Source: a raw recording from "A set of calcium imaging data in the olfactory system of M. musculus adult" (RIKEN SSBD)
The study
In vivo two-photon calcium imaging in adult mice of sensory neuron cell bodies, their axon terminals in glomeruli, and mitral/tufted cells, comparing activity during nasal airflow and during odors at several dilutions.

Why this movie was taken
It is one trial of an odor series, not chosen for what it shows. A living, tracheotomized mouse expresses GCaMP3 (brighter when calcium rises) in olfactory bulb mitral/tufted cells; that these are dendrites in glomeruli is inferred. Odor: triethylamine, 1:100 inferred from the file name. Artificial sniffing, about one cycle per 0.6 s (inferred). Stimulus times are not recorded; onset near 55 s is inferred from sampled trials of the series. Both panels show the same 509 x 509 µm field. Left: fluorescence (gray). Right: dF/F against the 48-53 s mean: black no change, red to yellow to white increase, blue to cyan decrease. 88 frames, 0.429 s apart, 3-frame running mean, cover 39.9-77.3 s of an 81 s recording. There is no motion or bleaching correction, so tissue shifts can appear as dF/F. Sniffs are not resolved; flicker or banding may be aliasing.

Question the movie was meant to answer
Does fluorescence in the field change around the inferred odor time, and if so where, in which direction and for how long?

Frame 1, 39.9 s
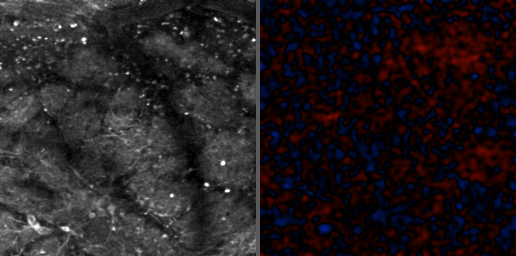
The mitral and tufted cells, the output neurons of the olfactory bulb, are probably seen here through their apical dendritic tufts, each of which normally fills a single glomerulus. The rounded patches of fine GCaMP3-labelled neuropil fit such glomeruli, separated by darker gaps, some of them perhaps shadows of blood vessels. A few bright cell bodies with branching processes are probably superficial tufted cells. The small bright dots are of uncertain origin.

From other work, sensory neurons expressing the same receptor converge on one glomerulus and release glutamate onto these tufts. Depolarization opens calcium channels and NMDA receptors, while local interneurons restrain transmitter release and firing. Airflow alone can drive some glomeruli, so the artificial sniffing supplies a background on which triethylamine, an amine, should excite some glomeruli and perhaps suppress others.

The network is now in its pre-odor state, about 15 s before the inferred onset. Calcium across most glomeruli differs from the reference level only by a fine mixture of small rises and falls, mostly noise. Two glomerulus-sized regions on one side of the dark gap sit weakly above that level. They could reflect spontaneous or airflow-driven activity, but slow bleaching or drift toward the later baseline could look the same.

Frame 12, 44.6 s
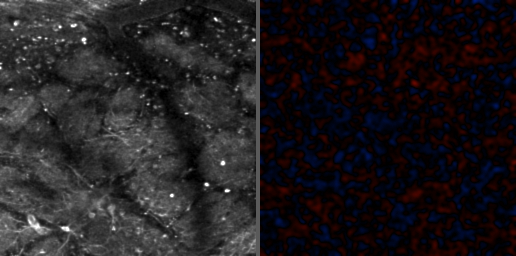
One glomerulus beside the dark gap probably carries weak background activity at first, then settles, while most of the network stays near its resting calcium. Its GCaMP3 signal is about 5% above reference at 39.9 s, slips to about 3%, forms its clearest patch at 41.6 s, filling much of the glomerulus, then fades to reference by 44.6 s. A signal with the outline of one glomerulus suggests shared input to the tufts there, from spontaneous or airflow-driven sensory terminals or from local circuits. The patch at 41.6 s only regains the starting level, so it need not be a separate bout: sniff-driven activity sampled at changing phases would make a slowly settling signal come and go like this. Bleaching alone would not give the partial return, and the tissue hardly shifts sideways.

The other weakly raised region, farther along the same side of the gap, also falls toward reference but keeps a faint patchy excess. One bright cell body, probably a tufted cell, dips below its reference near 42.5–42.9 s, after being slightly above it at 40.8 s, so it probably fluctuates on its own. By 44.6 s no glomerulus stands out clearly, about 10 s before the inferred odor.

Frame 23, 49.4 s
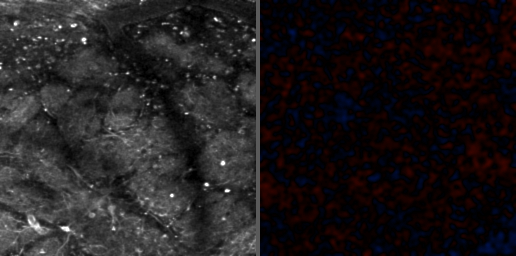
The glomerular network remains in its pre-odor state, with only weak fluctuations that come and go in different glomeruli. The clearest is in the streaky neuropil at the field's far lower corner, on the same side as the dark gap's lower end. Its GCaMP3 signal rises as one coherent patch at 45.5 s, has mostly gone by 46.3 s, and lies slightly below reference at 49.4 s. Across the gap from the main cluster of glomeruli, one glomerulus dips weakly at 48.5 s and recovers by 49.4 s, when the glomerulus next to it is faintly raised.

Different timing in separate glomeruli would fit independent background input to their tufts, perhaps airflow-driven, with local inhibition possibly contributing to the dip. However, the changes are close to noise, and sniff aliasing or tissue shifts, especially at the field edge, could produce them. This makes the earlier bout less distinctive. No lasting change precedes the inferred odor; from 48 s, frames also belong to the reference, so small deviations are expected.

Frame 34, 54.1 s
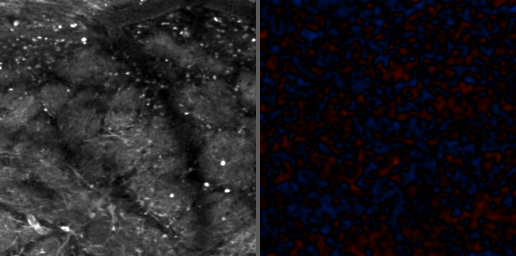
One bright cell, probably a superficial tufted cell, appears to have a brief calcium transient on its own, about 5 s before the inferred odor. At 50.2 s the GCaMP3 signal rises in its cell body and along one thin process reaching into the neighbouring neuropil. By 51.1 s the process has faded and only the cell body remains raised. A short burst of action potentials, spreading back into the dendrite and opening its calcium channels, would do this; the matching cell shape favours activity over noise, though slight movement of so bright a cell remains possible. Its dip at 51.9–53.2 s need not mean inhibition, because the transient itself raises the reference mean; by 54.1 s it has almost gone.

The glomeruli do not join in. One across the gap is weakly raised until 51.1 s, and the far lower corner again at 53.2 s, within earlier fluctuations. The faint field-wide fall around 52 s could be drift or sniff aliasing. No odor response is visible yet.

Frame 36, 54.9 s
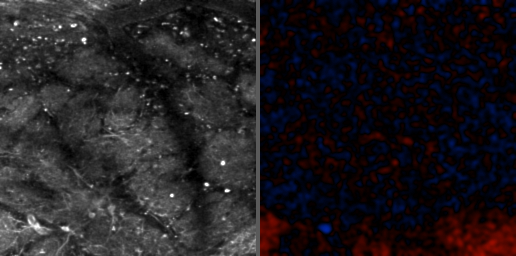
The mitral and tufted tufts in several glomeruli along the lower edge of the field probably begin their odor response here. GCaMP3 shows only a weak rise in the far lower corner through 54.5 s. By 54.9 s that corner is broadly and coherently raised by about 12%, with another patch at the opposite lower corner and weaker signal between them, clearly above the earlier fluctuations. This timing fits triethylamine driving sensory terminals to release glutamate onto the tufts, whose depolarization then lets calcium in.

The rest of the network stays near reference, but this is probably not selectivity: the rise starts at about the same height across separate glomeruli and strengthens toward the edge. If the scan runs downward, the lower edge is sampled last, so an onset falling late in a scan would appear there first. A tissue shift is unlikely, because the bright landmarks stay in place. Among the raised neuropil, one bright cell body, probably a tufted cell, lies about 13% below reference. Local inhibition could do this, but the cell fluctuated by as much before.

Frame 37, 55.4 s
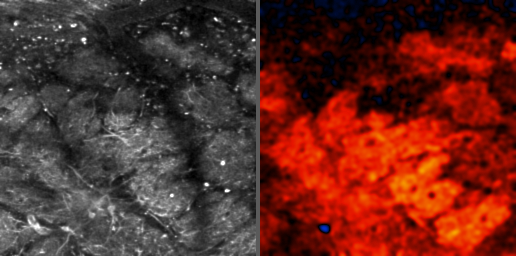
The odor response now spreads to most of the mitral and tufted dendritic tufts within one frame interval. GCaMP3 is strongly raised, by about 40%, across the main cluster of glomeruli and those beside the lower dark gap and just across it. Near-simultaneous onset fits parallel sensory input to many glomeruli rather than a wave passing between them; downward scanning could still explain the lower edge's lead. At this fairly strong inferred concentration, triethylamine may recruit many receptor types, with dendritic glutamate release perhaps amplifying the drive within each glomerulus.

Recruitment is uneven. Higher up across the gap, the elongated glomerulus and the one between it and the round glomerulus respond at about half that strength. One glomerulus at the cluster's upper margin stays near reference beside responding neighbours, as do the region above it and the top edge. They may lack sensitive receptors, be inhibited, or respond later. Fine dendrites brighten too, supporting calcium entry over tissue shift, while a bright round body within the strongest patch hardly changes and may be inactive. The dipping cell remains below reference.

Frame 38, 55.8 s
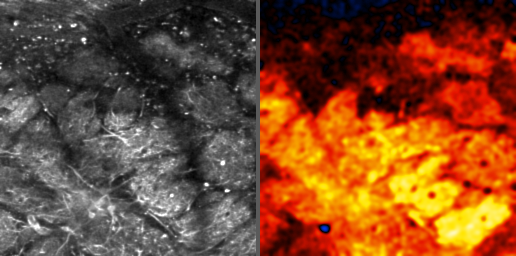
Calcium keeps building in the mitral and tufted tufts, so excitatory drive is still outpacing calcium clearance. GCaMP3 climbs further in nearly every glomerulus already recruited, most in the two by the lower end of the dark gap, keeping roughly the same ranking. The running mean and GCaMP3's own kinetics stretch any onset, so the underlying rise could be sharper; averaging may also have contributed to the lower edge's apparent lead.

Across the gap, one glomerulus that was only weakly and patchily raised at 55.4 s is now raised throughout, and another at the opposite edge brightens strongly. Weaker or less sensitive receptor input could delay them. The upper-margin glomerulus and uppermost regions stay near reference, so this increasingly looks like selectivity rather than lateness.

Several bright round bodies rise far less than the surrounding neuropil. They may be inactive cells, or saturated or autofluorescent ones; high baseline brightness also shrinks dF/F. The dipping cell remains below reference.

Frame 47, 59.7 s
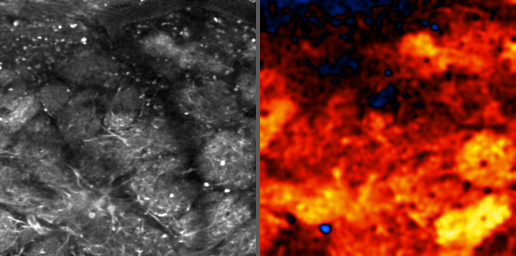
The network passes its peak and splits into brief and lasting responders. Calcium in the tufts peaks between about 56.2 and 57.1 s. The main cluster beside the gap peaks first and has halved by 58.0 s, while the far-lower-corner glomerulus stays strongly raised. The late-brightening round glomerulus across the gap and the one at the opposite edge peak at about 56.7 s, stay bright to about 58.0 s, then fade more slowly. The neuropil around the branching cells and a patch high across the gap, part of the elongated upper glomerulus, also outlast the cluster. Late onset therefore need not mean weak input, as I suggested earlier.

Shared GCaMP3 decay or odor ending alone would not easily explain such different time courses. Receptor adaptation, presynaptic inhibition of sensory terminals or local inhibition, varying among glomeruli, probably shape them.

From about 58.0 s, after a trace of excitation, the upper-margin glomerulus and part of a region above it lie weakly below reference. Lateral inhibition of airflow-driven activity would fit; drift remains possible, though the tissue has moved sideways very little.

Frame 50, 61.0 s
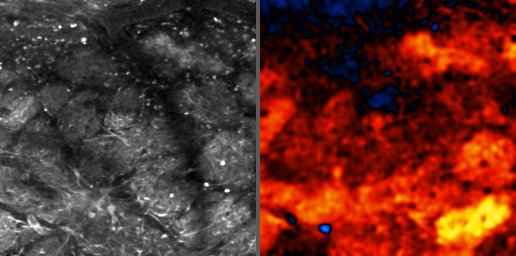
Calcium continues to fall in most mitral and tufted tufts, so clearance now exceeds entry, but the far-lower-corner glomerulus declines far less. GCaMP3 loses about a third in the round glomerulus across the gap and in the one at the opposite edge, and more in the main cluster, but only about a tenth in the far-lower-corner glomerulus; the patch high across the gap is intermediate. So slow a decline probably needs continuing depolarization, from persistent sensory input or recurrent dendritic excitation, although near-saturated indicator could hide part of the fall.

As the cluster's diffuse signal drops, some finer structures stand out: a dendrite of the branching cells, the rim of one glomerulus, and a bright tuft with its process just below the unresponsive upper-margin glomerulus. These probably keep more calcium than their neighbours.

The dips in that upper-margin glomerulus and the region above it persist and widen slightly, which fits sustained inhibition. Fading out-of-focus light from responding neighbours could also unmask them, and the similar dip along the top edge keeps drift possible.

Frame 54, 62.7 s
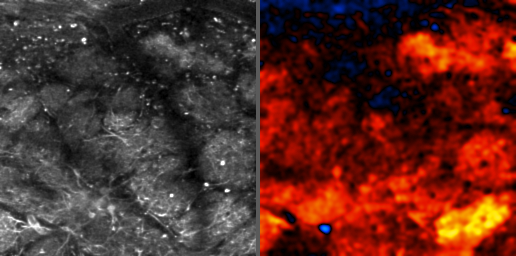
The tufts are now separating further into those returning to rest and those still being driven. Calcium clears steadily from the round glomerulus across the gap, and the opposite-edge glomerulus fades until it barely stands out from its neighbours. The far-lower-corner glomerulus keeps about nine-tenths of its GCaMP3 signal, declining slowly through a flicker. The patch high across the gap stays level, and the neuropil around the branching cells also changes little.

The high patch and the round glomerulus had similar dF/F at 61.0 s, yet only the latter has clearly fallen. Saturation alone is therefore a weaker explanation for the plateaus; persistent sensory input or slower adaptation, differing between glomeruli, is more likely, although baseline differences limit the comparison.

The dip in the upper-margin glomerulus does not deepen as its neighbours fade and becomes slightly smaller and patchier. This weakens my unmasking explanation and would fit waning inhibition, but the change is near noise. The dipping cell has sunk gradually to about 30% below reference, well beyond its pre-odor swings, while the tissue hardly moves sideways. Odor-evoked inhibition of this cell is now likelier than movement, although a focus change cannot be excluded. The top-edge dip also persists and could be drift.

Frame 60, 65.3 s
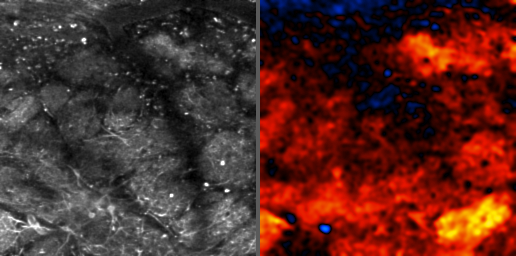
The network stays in its slow late phase: most mitral and tufted tufts lose calcium gradually, while a few glomeruli are still strongly driven. GCaMP3 fades a little more in the round glomerulus across the gap and in the remains of the main cluster. The bright tuft below the upper-margin glomerulus, which had kept its calcium longer, now sinks into its surroundings. The far-lower-corner glomerulus remains by far the strongest, with at most a slight fall after 64.0 s, and the high patch across the gap barely changes.

About 10 s after onset, these plateaus far outlast GCaMP3's decay after brief activity, known from other work to take roughly a second or less. Continued calcium entry is therefore likely, but with odor offset unrecorded, ongoing stimulation and after-activity cannot be separated.

The upper-margin dip persists, so the waning inhibition I suggested is not supported. New small dips beside it reach into the sparsely labelled gap, where noise or drift is likelier than inhibited tufts.

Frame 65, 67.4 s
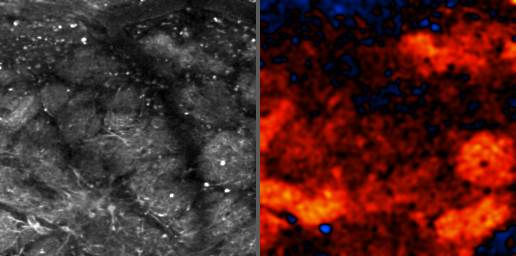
The slow late phase ends abruptly: at 67.4 s some glomeruli lose calcium while others gain it. Until 67.0 s the network fades only slightly. The far-lower-corner glomerulus then drops sharply, as does the bright neuropil at the opposite lower corner, and the glomerulus above the round one across the gap falls close to reference. The round glomerulus, the opposite-edge one and the neuropil beside the branching cells brighten together.

Odor ending about 12 s after onset could explain this, although its timing is unrecorded. Sustained tufts would lose sensory drive, while others would rebound as inhibition lifts or receive off-driven input. Opposite changes within one frame are hard to explain by calcium clearance alone, and the rise fills the round glomerulus to its margin, favoring synaptic activity over tissue shift. Movement could still contribute, especially to the new dip below reference at the extreme lower corner. The bright, dipping cell stays low, so it does not follow this switch.

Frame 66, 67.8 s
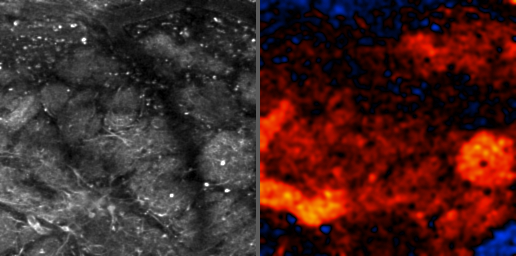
The presumed offset transition is still under way: tufts that had been held active keep losing calcium, while the rebounding ones keep theirs. The far-lower-corner glomerulus falls from strongly to only weakly raised, and the high patch across the gap, nearly flat for several seconds, now fades clearly. Loss of sensory drive would fit both. The running mean spreads any sudden stop over several frames, so the underlying change may be sharper.

The round glomerulus rises slightly further, and the neuropil beside the branching cells stays bright. Two frames of elevation support a real off-response, through release from inhibition or delayed input, rather than flicker.

Both extreme lower corners now lie below reference, the one beside the falling glomerulus more deeply and widely. Post-odor inhibition of airflow-driven activity could produce this undershoot, but a tissue shift remains plausible at the edge. The dipping cell moves partway back toward reference, so my remark that it ignores the switch is less certain.

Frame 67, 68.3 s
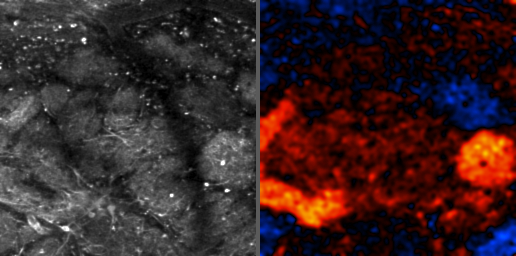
The glomerulus just above the round one now passes from rest into suppression, while the round glomerulus stays excited and brightens slightly. Its GCaMP3 signal drops below reference across most of its neuropil, and this coherent, glomerulus-sized dip with sharply opposite activity next door is hard to explain by drift or noise. The round glomerulus also keeps its outline, which argues against a local tissue shift.

A fall below the pre-odor level implies that these tufts had some calcium to lose, probably from airflow-driven or spontaneous activity. Adapted sensory terminals could deliver less of that drive, or local interneurons could inhibit it. The round glomerulus may contribute through lateral inhibition, but proximity alone cannot show that.

Meanwhile the high patch clears almost to reference, and the far-lower-corner glomerulus keeps only patchy excess. The neuropil beside the branching cells remains elevated. The dip at the opposite lower corner grows, making post-odor suppression at several sites more plausible, though edge movement remains possible there.

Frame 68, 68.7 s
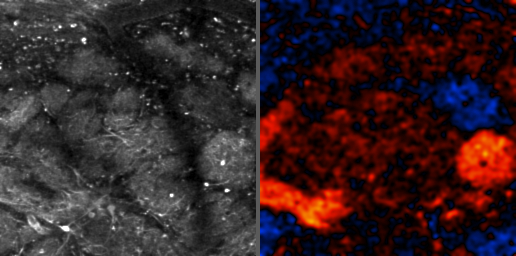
The off-response appears to have passed its peak in the neuropil, as the tufts that brightened at the switch now begin to lose calcium. The opposite-edge glomerulus falls most clearly, by over a third, while the round glomerulus and the neuropil beside the branching cells dim by about a fifth. A brief rebound, with calcium clearance now overtaking a fading input, would fit.

Other elements that were low during the odor now reverse. The dipping cell, probably a tufted cell, has crossed its reference and stands about 25% above it. The upper-margin glomerulus and the region above it are also raised, by about 10%. Excitation after suppression fits release from inhibition; off-responses of single cells around glomeruli are known from other work (PMC3578271).

The glomerulus above the round one stays suppressed across most of its neuropil. It shows no relief as the round glomerulus starts to dim, so there is still no sign that the round one is driving this dip, although inhibition could outlast its trigger. Reduced airflow-driven sensory input remains equally possible. The lower-corner dip on the round glomerulus's side becomes shallower, so early recovery and tissue movement cannot be separated there.

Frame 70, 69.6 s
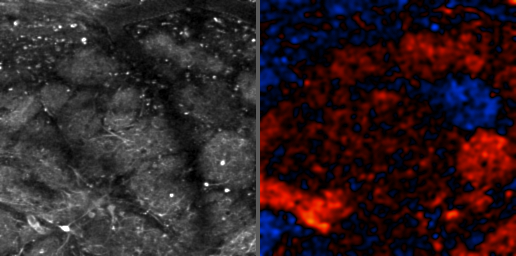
The off-response is now clearly decaying where it began, while other tufts become active late. Calcium falls steadily in the round glomerulus, and the opposite-edge glomerulus sinks almost into its weakly raised surroundings. The neuropil beside the branching cells fades more slowly. These different rates suggest a transient input that wanes at different speeds in each glomerulus.

The elongated upper glomerulus, which was strongly excited during the odor and had cleared almost to reference by 68.3 s, shows a coherent GCaMP3 increase across most of its neuropil. Its tufts probably receive a second, weaker drive, from lifted inhibition or returning airflow-driven input. The formerly dipping cell climbs further, to about 40% above reference, and the upper-margin glomerulus stays weakly raised, so both have changed sign since the odor period. The lower-corner neuropil on the round glomerulus's side also swings from below reference to above it, so its undershoot was brief; spontaneous activity or edge movement could contribute.

The glomerulus between the round and elongated ones stays suppressed. Its dip hardly eases as the round one dims, further weakening the idea that the round one directly sustains it.

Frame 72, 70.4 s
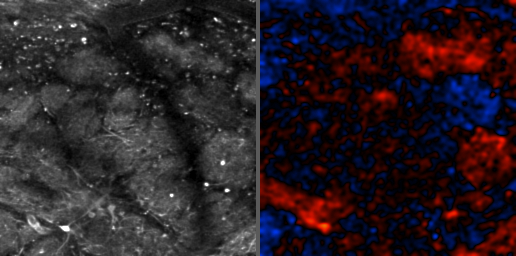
The off-response is passing from the early rebounders to the late one. GCaMP3 keeps falling in the round glomerulus and in the neuropil beside the branching cells, so calcium clearance there still exceeds a waning input. The elongated upper glomerulus instead strengthens slightly and fills in along its length. Because it rises while most of the field drifts faintly downward, a field-wide brightness change cannot explain it. Its tufts probably receive a separate, delayed drive, from slow release of inhibition or recovering airflow-driven sensory input.

The suppressed glomerulus between them becomes a little shallower and patchier, perhaps the start of recovery. It eases while the elongated neighbour gains calcium, so simple lateral inhibition from that neighbour is not evident either.

Most of the main cluster, and the weakly raised opposite-edge neuropil, return to a near-noise mixture around reference, as expected once the odor drive has gone. The general dimming, also seen along the top edge, may include drift or sniff aliasing.

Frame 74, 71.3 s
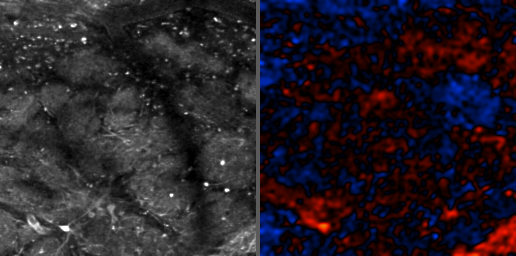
The off-responses are ending in the round glomerulus and the neuropil beside the branching cells, while the tufts in the far lower corner, on the round glomerulus's side, become more active again. GCaMP3 in the round glomerulus falls close to noise by 71.3 s, leaving a thin streak near its upper margin that may be a dendrite holding calcium longer, or a dendrite displaced by the slight tissue drift now present. The elongated upper glomerulus dims along its whole length at 71.3 s. A drop this short could come from sniff-driven activity caught at an unfavourable phase, so its late drive has not necessarily ended. The neuropil beside the branching cells dims too, although the formerly dipping cell at its edge stays about 40% above reference, so its off-response far outlasts that of the neuropil.

The suppressed glomerulus remains about 8% below reference as both active neighbours fade, so neither seems to sustain it. Lasting loss of airflow-driven input or slower local inhibition is likelier.

The corner neuropil brightens coherently over both frames. This tissue also fluctuated before odor, so returning background drive is plausible, but edge movement could contribute.

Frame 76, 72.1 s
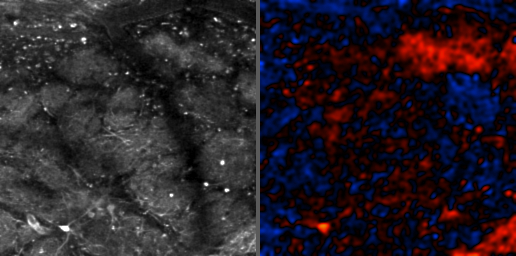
The elongated upper glomerulus is strongly active again, so the dimming a moment earlier was only a short trough in its late drive. GCaMP3 rises along its whole length by 71.7 s and holds at 72.1 s, near 18%. Its tufts probably still receive excitation, either as recovering airflow-driven sensory input or from local tufted cells released from inhibition. This glomerulus has flickered weakly about every 1.5 s since before the odor, as 0.6 s sniffs sampled at this frame rate would, so one continuing sniff-locked drive explains the trough better than separate bouts.

The suppressed glomerulus next to it keeps its dip, only slightly shallower at 72.1 s, and a sharp border separates the two. Because the dip does not deepen as its neighbour surges, simple lateral inhibition from that neighbour looks even less likely.

The neuropil beside the branching cells clears almost to reference, while the formerly dipping cell reaches about 45% above it, probably through its own continued firing. The far lower corner remains active, so background drive may be returning there too, though a tissue drift of half a micrometre or so could contribute at such an edge.

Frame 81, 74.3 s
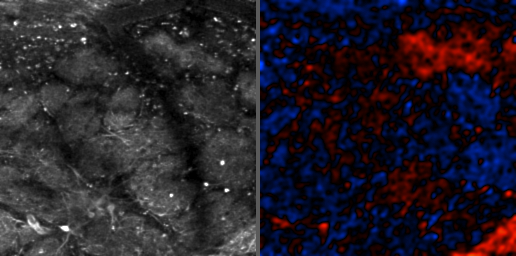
The round glomerulus across the gap now passes from its finished off-response into weak suppression. Its GCaMP3 signal is a patchy mixture of small dips until 73.0 s, then sinks below reference across much of its neuropil from 73.4 s and stays there, about 7% down. The tufts have probably lost some airflow-driven input, or slow local inhibition has followed their rebound. A weak rise in the main cluster's glomerulus beside the lower dark gap argues against general dimming, although drift could still contribute to so shallow a dip.

The elongated upper glomerulus holds its calcium to about 73.9 s and loses roughly a third at 74.3 s, within the flicker seen before. Its drive has now lasted over two seconds since the trough, so it is sustained rather than a single burst. The suppressed glomerulus beside it remains low, with at most a very gradual easing since its deepest point. The far lower corner stays active, while the formerly dipping cell falls to about half its peak excess, as expected if its off-firing is waning.

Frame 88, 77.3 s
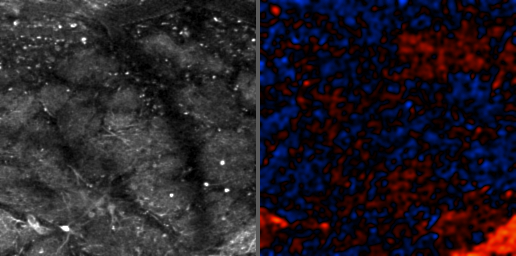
The elongated upper glomerulus keeps its late drive going to 76.9 s, then loses about half its signal at 77.3 s. The main cluster's weak rise beside the lower dark gap, slightly stronger at 76.4 s, fades too, while both lower corners gain GCaMP3 signal and the far-lower-corner activity spreads into adjoining neuropil. This pattern, with upper tissue falling as the lower edge rises, resembles 71.3 s. A sniff-related signal sampled at different phases down the scan could produce it, and the two troughs are a whole number of such 1.5 s cycles apart, so the late drive is probably prolonged and this last fall need not be its end.

The suppressed glomerulus has eased to a few percent below reference, about half or less of its deepest dip, with only a small setback at 77.3 s. This points to slow recovery, as returning airflow-driven input or fading inhibition would give. The round one stays weakly low. The formerly dipping cell, almost back to reference at 75.2 s, rises again to about 25% by 76.4 s, so its firing probably resumed. About 10 s after the presumed offset, the network has not fully returned to its pre-odor state; uncorrected drift may contribute to the weakest differences.

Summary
In the olfactory bulb, sensory terminals probably excite mitral and tufted tufts within each glomerulus, while interneurons restrain them. Before odor, GCaMP3 showed only weak fluctuations, partly aliased sniffing, and one brief event in a tufted-like cell (50.2 s). Tufts brightened from 54.9 s, widely by 55.4 s, and peaked between 56.2 and 57.1 s. The main cluster halved by 58.0 s, whereas the far-lower glomerulus declined slowly, still near 60% at 65.3 s, and the elongated upper glomerulus (the high patch) held a plateau, implying continued calcium entry.

At 67.4 s, the sustained glomerulus dropped while the round one rose, as odor offset would predict. The glomerulus between the round and elongated ones, earlier excited, fell about 10% below reference by 68.3 s and recovered only partly by 77.3 s. The elongated glomerulus nearly cleared at 68.3 s, then rose again. A cell low throughout the odor swung to about 45% above reference. The late corner activity lies mainly in neuropil beside the sustained glomerulus.

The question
Yes, although odor timing stays inferred. Fluorescence clearly rises: weakly along the lower edge at 54.9 s, probably because the scan reached it last, then across most lower and middle glomeruli and several upper ones at 55.4 s. The increase is brief in the main cluster but lasts about 12 s in the far-lower and elongated glomeruli. Decreases are weaker: the upper-margin glomerulus dips from about 58 s, and the one above the round glomerulus from 68.3 s. Two repeat trials of the same odor show a similar onset near 55 s, a switch near 67–68 s and the same suppressed and rebounding glomeruli, so drift is a poor explanation for these. The elongated glomerulus's late rise recurs clearly in only one of them. Top-edge dips are less secure. Without recorded stimulus times or a blank trial, the movie cannot prove that triethylamine caused each change or that 67.4 s is odor offset.

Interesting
1. The glomerulus above the round one is excited at 55.4 s but suppressed after 68 s, while the round one rebounds. In other recordings, suppressed mitral/tufted calcium usually came with reduced glutamate input (PMC8059884), which favours lost airflow-driven input over lateral inhibition; slow inhibition remains possible. Confidence in the opposite signs is high, in mechanism low. Test: image sensory terminals and tufts together, with and without airflow, then block GABA receptors.

2. The upper-margin glomerulus dips by about 5% during the odor (65.3 s) but is raised by about 12% at 69.6 s, perhaps through release from inhibition. The reversal is present in the repeats, so confidence in it is moderate, in mechanism low. Test: average motion-corrected, sniff-locked repeats, with timed offsets and blanks.

3. The bright dipping cell falls to about 30% below reference during the odor, then rises well above it from 68.3 s, so it may be an odor-inhibited, off-responsive tufted cell. The rise follows in both repeats, with smaller odor dips. Confidence is moderate to high for the sign change: its 50.2 s transient inflated the reference by only a few percent, and sideways drift stayed well under a micrometre. Test: use an earlier baseline, then targeted electrical recording.

